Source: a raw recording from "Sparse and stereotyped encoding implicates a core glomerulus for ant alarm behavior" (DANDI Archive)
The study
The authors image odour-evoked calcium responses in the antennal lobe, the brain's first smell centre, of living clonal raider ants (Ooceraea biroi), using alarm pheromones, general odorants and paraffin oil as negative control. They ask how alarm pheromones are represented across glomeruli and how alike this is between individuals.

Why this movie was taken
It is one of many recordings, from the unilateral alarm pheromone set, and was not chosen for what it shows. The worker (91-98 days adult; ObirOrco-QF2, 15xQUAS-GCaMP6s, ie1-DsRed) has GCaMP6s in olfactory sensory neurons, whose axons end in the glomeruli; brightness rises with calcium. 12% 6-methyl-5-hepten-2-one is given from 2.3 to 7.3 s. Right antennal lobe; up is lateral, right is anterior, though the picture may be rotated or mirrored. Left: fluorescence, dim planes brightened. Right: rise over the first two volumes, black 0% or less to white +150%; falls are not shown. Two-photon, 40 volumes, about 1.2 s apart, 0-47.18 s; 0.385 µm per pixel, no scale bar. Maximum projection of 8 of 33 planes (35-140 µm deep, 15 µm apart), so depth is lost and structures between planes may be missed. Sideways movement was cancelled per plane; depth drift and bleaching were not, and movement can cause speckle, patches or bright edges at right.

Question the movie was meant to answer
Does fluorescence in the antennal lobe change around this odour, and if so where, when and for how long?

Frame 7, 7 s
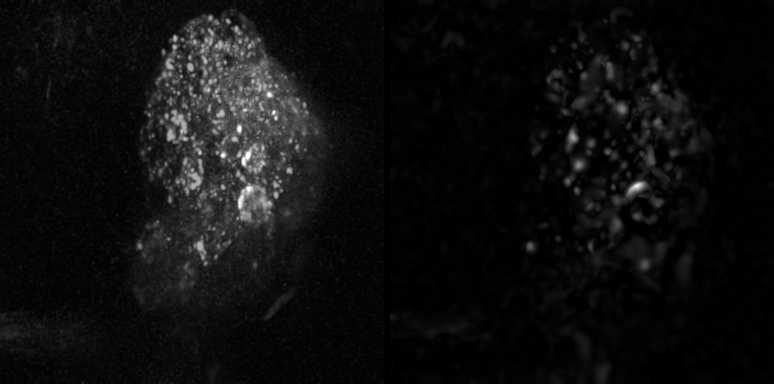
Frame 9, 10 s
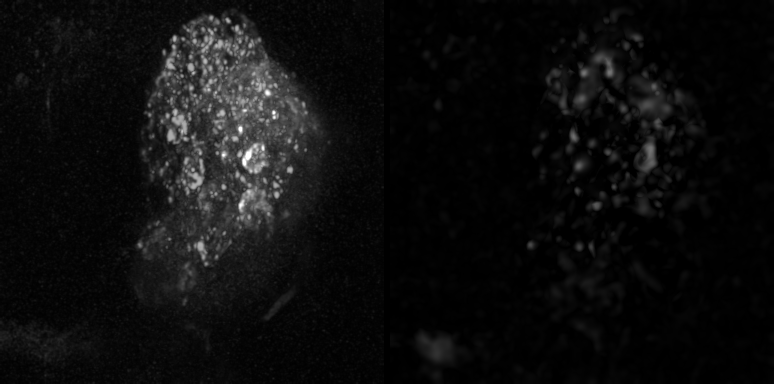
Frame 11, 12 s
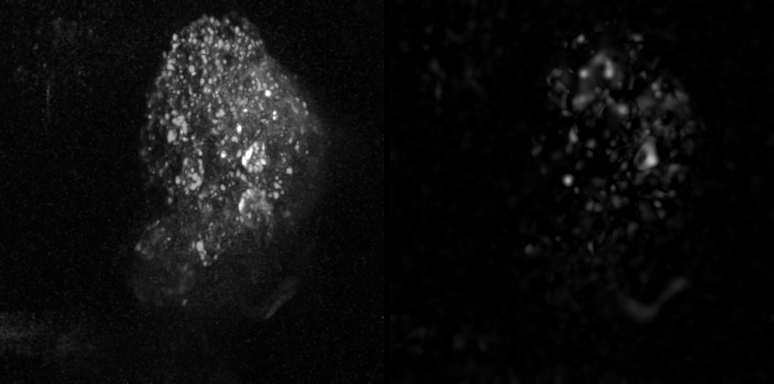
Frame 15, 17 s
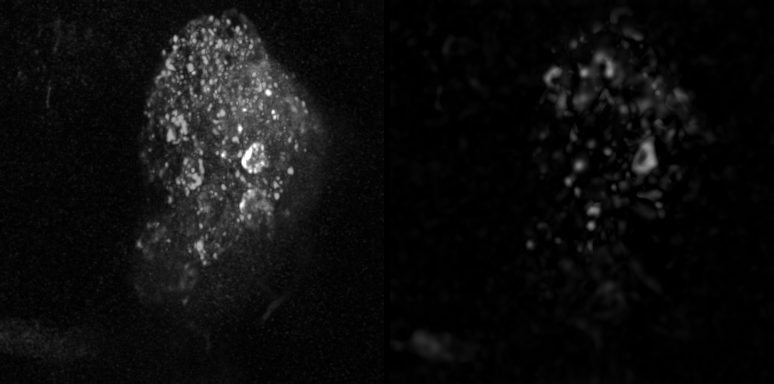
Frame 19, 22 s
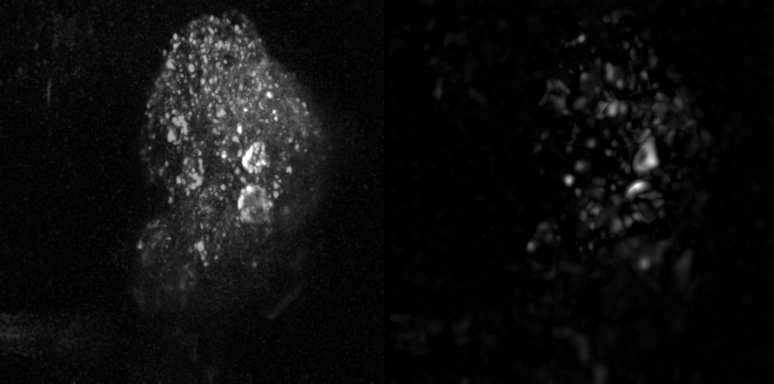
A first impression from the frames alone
One glomerulus brightens late and stays bright about 40 s after a 5 s alarm-odour pulse. Seen: this glomerulus stays near baseline through most of the odour. It starts to brighten at about 7 s as the odour ends, builds smoothly to a plateau at about 17-33 s, and is still raised at 47 s. It stays raised through the abrupt tissue shifts at 22, 31 and 46 s, and no other glomerulus shows such a graded rise. Established: GCaMP6s usually fades within a few seconds once calcium falls, so the indicator alone does not explain the duration. Inference: its sensory terminals probably keep elevated calcium, through lingering odour, prolonged receptor firing or slow calcium clearance. A lasting signal in one narrow channel could hold an alarm state after the odour has gone. Slow drift may add to the size of the rise.

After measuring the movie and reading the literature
One odour channel glows long after the odour
In two of three clonal raider ants, a five-second puff of one alarm-type odour was followed by a slow brightening of one spot in the smell centre that lasted until filming stopped, about 40 seconds later; this happened in both trials of one ant but not when that ant was given a different alarm odour, and the cause of the long duration is untested.

What could not be tested comes first: no paraffin movie, odour-sensor trace, full depth registration or spikes were available, so the cause of the long signal stays open.

A five-second pulse of 6-methyl-5-hepten-2-one is followed by a lasting brightening of one rim-bright glomerulus. It is nearly flat through frame 6, starts to rise at frame 7 (7.3 s), passes 40% at 13-14 s and is still 30-41% up at the end. Relative to a surrounding ring the late rise is 0.49; none of 379 other discs reaches it. Slips that jolt the larger neighbour barely move it. 

In the same ant's second trial the onset frame and curve repeat (+0.58; 0 of 347 discs). In a second ant a similarly placed glomerulus rises and stays up (+0.38; 0 of 238). In a third ant the rise is no larger than drift gives elsewhere (19 of 416 discs), so it does not count. The tally is 3 of 4 movies and 2 of 3 ants. In the first ant's single 4-methyl-3-heptanone movie the glomerulus is visible and dims (-21%), though other spots there stay bright, so lasting rises are not unique to this odour. Movement in that trial makes it an imperfect contrast.

The projection could contribute. It takes the brightest of 8 planes 15 um apart, with dim planes boosted, so a slow depth shift could swap in a brighter part of the glomerulus. A matching curve in two trials makes that unlikely as the whole cause, but amplitudes are not trustworthy. Tracing the glomerulus through all 33 planes would settle it.

The delay is probably ordinary. The companion paper gives a 3 s delivery delay, takes frames 1-5 as baseline and 9-14 as peak, and another ant's 4-methyl-3-heptanone response begins at frame 6. Nothing requires an odour-offset response.

The duration is the interesting part. That other response is half gone at 26.6 s and near baseline by about 40 s; this one does not halve by 47 s. But odour, dose, ant and glomerulus differ. Lingering odour, prolonged firing and slow calcium removal all remain. Lower starting ratios in both trials suggest the state resets. The idea that it holds an alarm state is untested: no behaviour or downstream neuron was recorded.

The nearest paper opened, PMC11265976, shows sparse alarm-pheromone glomeruli by the same method, and fly sensory axons are known to outlast odours (PMC5960692). The source paper could not be read; its title suggests that selective, stereotyped activation is already reported. What may be left is this odour's long duration, in two ants.

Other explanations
1) Depth drift or the maximum projection choosing a brighter part of the glomerulus. For: 8 planes 15 um apart, texture changes, neighbour slips. Against: same onset frame and curve in the repeat, insensitive to slip frames, surroundings fall, absent in the 4-methyl-3-heptanone movie. About 10% as the whole cause; may alter amplitude.
2) Lingering odour in tubing, chamber or on the antenna. For: no odour-sensor trace in the record; slow rise. Against: 600 mL/min air in the companion Methods. Given a real signal, about 40% as main cause of the duration.
3) Prolonged receptor activation or firing. For: prolonged sensory-axon calcium occurs in flies given near-rectangular pulses. Against: no spikes recorded. About 40%.
4) Slow calcium clearance or indicator buffering. For: persistent plateau in a bright glomerulus. Against: brightness is still rising well after 7.3 s. About 20%.
5) Spontaneous, or evoked by the air switch. Against: not seen in the same ant's 4-methyl-3-heptanone trial; same onset frame in both trials of this odour. Below 10%; paraffin not testable.

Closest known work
Nearest opened: PMC11265976. Same species, transgenic line, indicator and, by its statement, method; sparse alarm-pheromone glomeruli; notes a slower decline of PGb responses to 3-hexanone in old ants. Differs: 6-methyl-5-hepten-2-one is in its reagents table but not its stimulus panel; no plateau to 47 s in the passages read.
PMC5960692 (opened in passages): fly sensory axons show on, off and prolonged calcium after odour offset. Differs: flies, 10 s pulses, general odours.
PMC9941220 (opened by keyword only, no match): alarm pheromone behaviour of this species.
PMC2841603 (abstract only): ant antennal lobe imaging with aliphatic odorants.
What is left as possibly new: the duration for this odour in this glomerulus, in 2 ants.

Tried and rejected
Dropped after checking: ant 16002066 as a repeat, because 19 of 416 other discs rise as much in that drifting movie.
Rejected: tissue slip as the cause; global gain or bleaching; saturation as the source (at most 22% of disc pixels saturate, in 16003056, and its never-saturated pixels rise about 40-57% over most of the plateau); an odour-offset response as unneeded, since another glomerulus starts as late.
Against the reading: automatic onset detection failed in 16003056 (moving early frames), where raw brightness also dips to -9% at frame 34 while the ring ratio stays +19%. In the same-ant 4-methyl-3-heptanone movie the target has a brief +19% at frame 4, in the same volume as a +31% jump of the lower neighbour that looks like a slip, and its surroundings then brighten or drift, so that contrast is one imperfect trial; within +/-12 px of the target the greatest ring-ratio change is +0.10. Other spots in that movie do rise lastingly (up to +0.44 for discs), so lasting rises are not unique to this odour or glomerulus. Literature searches on sulcatone and prolonged sensory responses found no direct match.

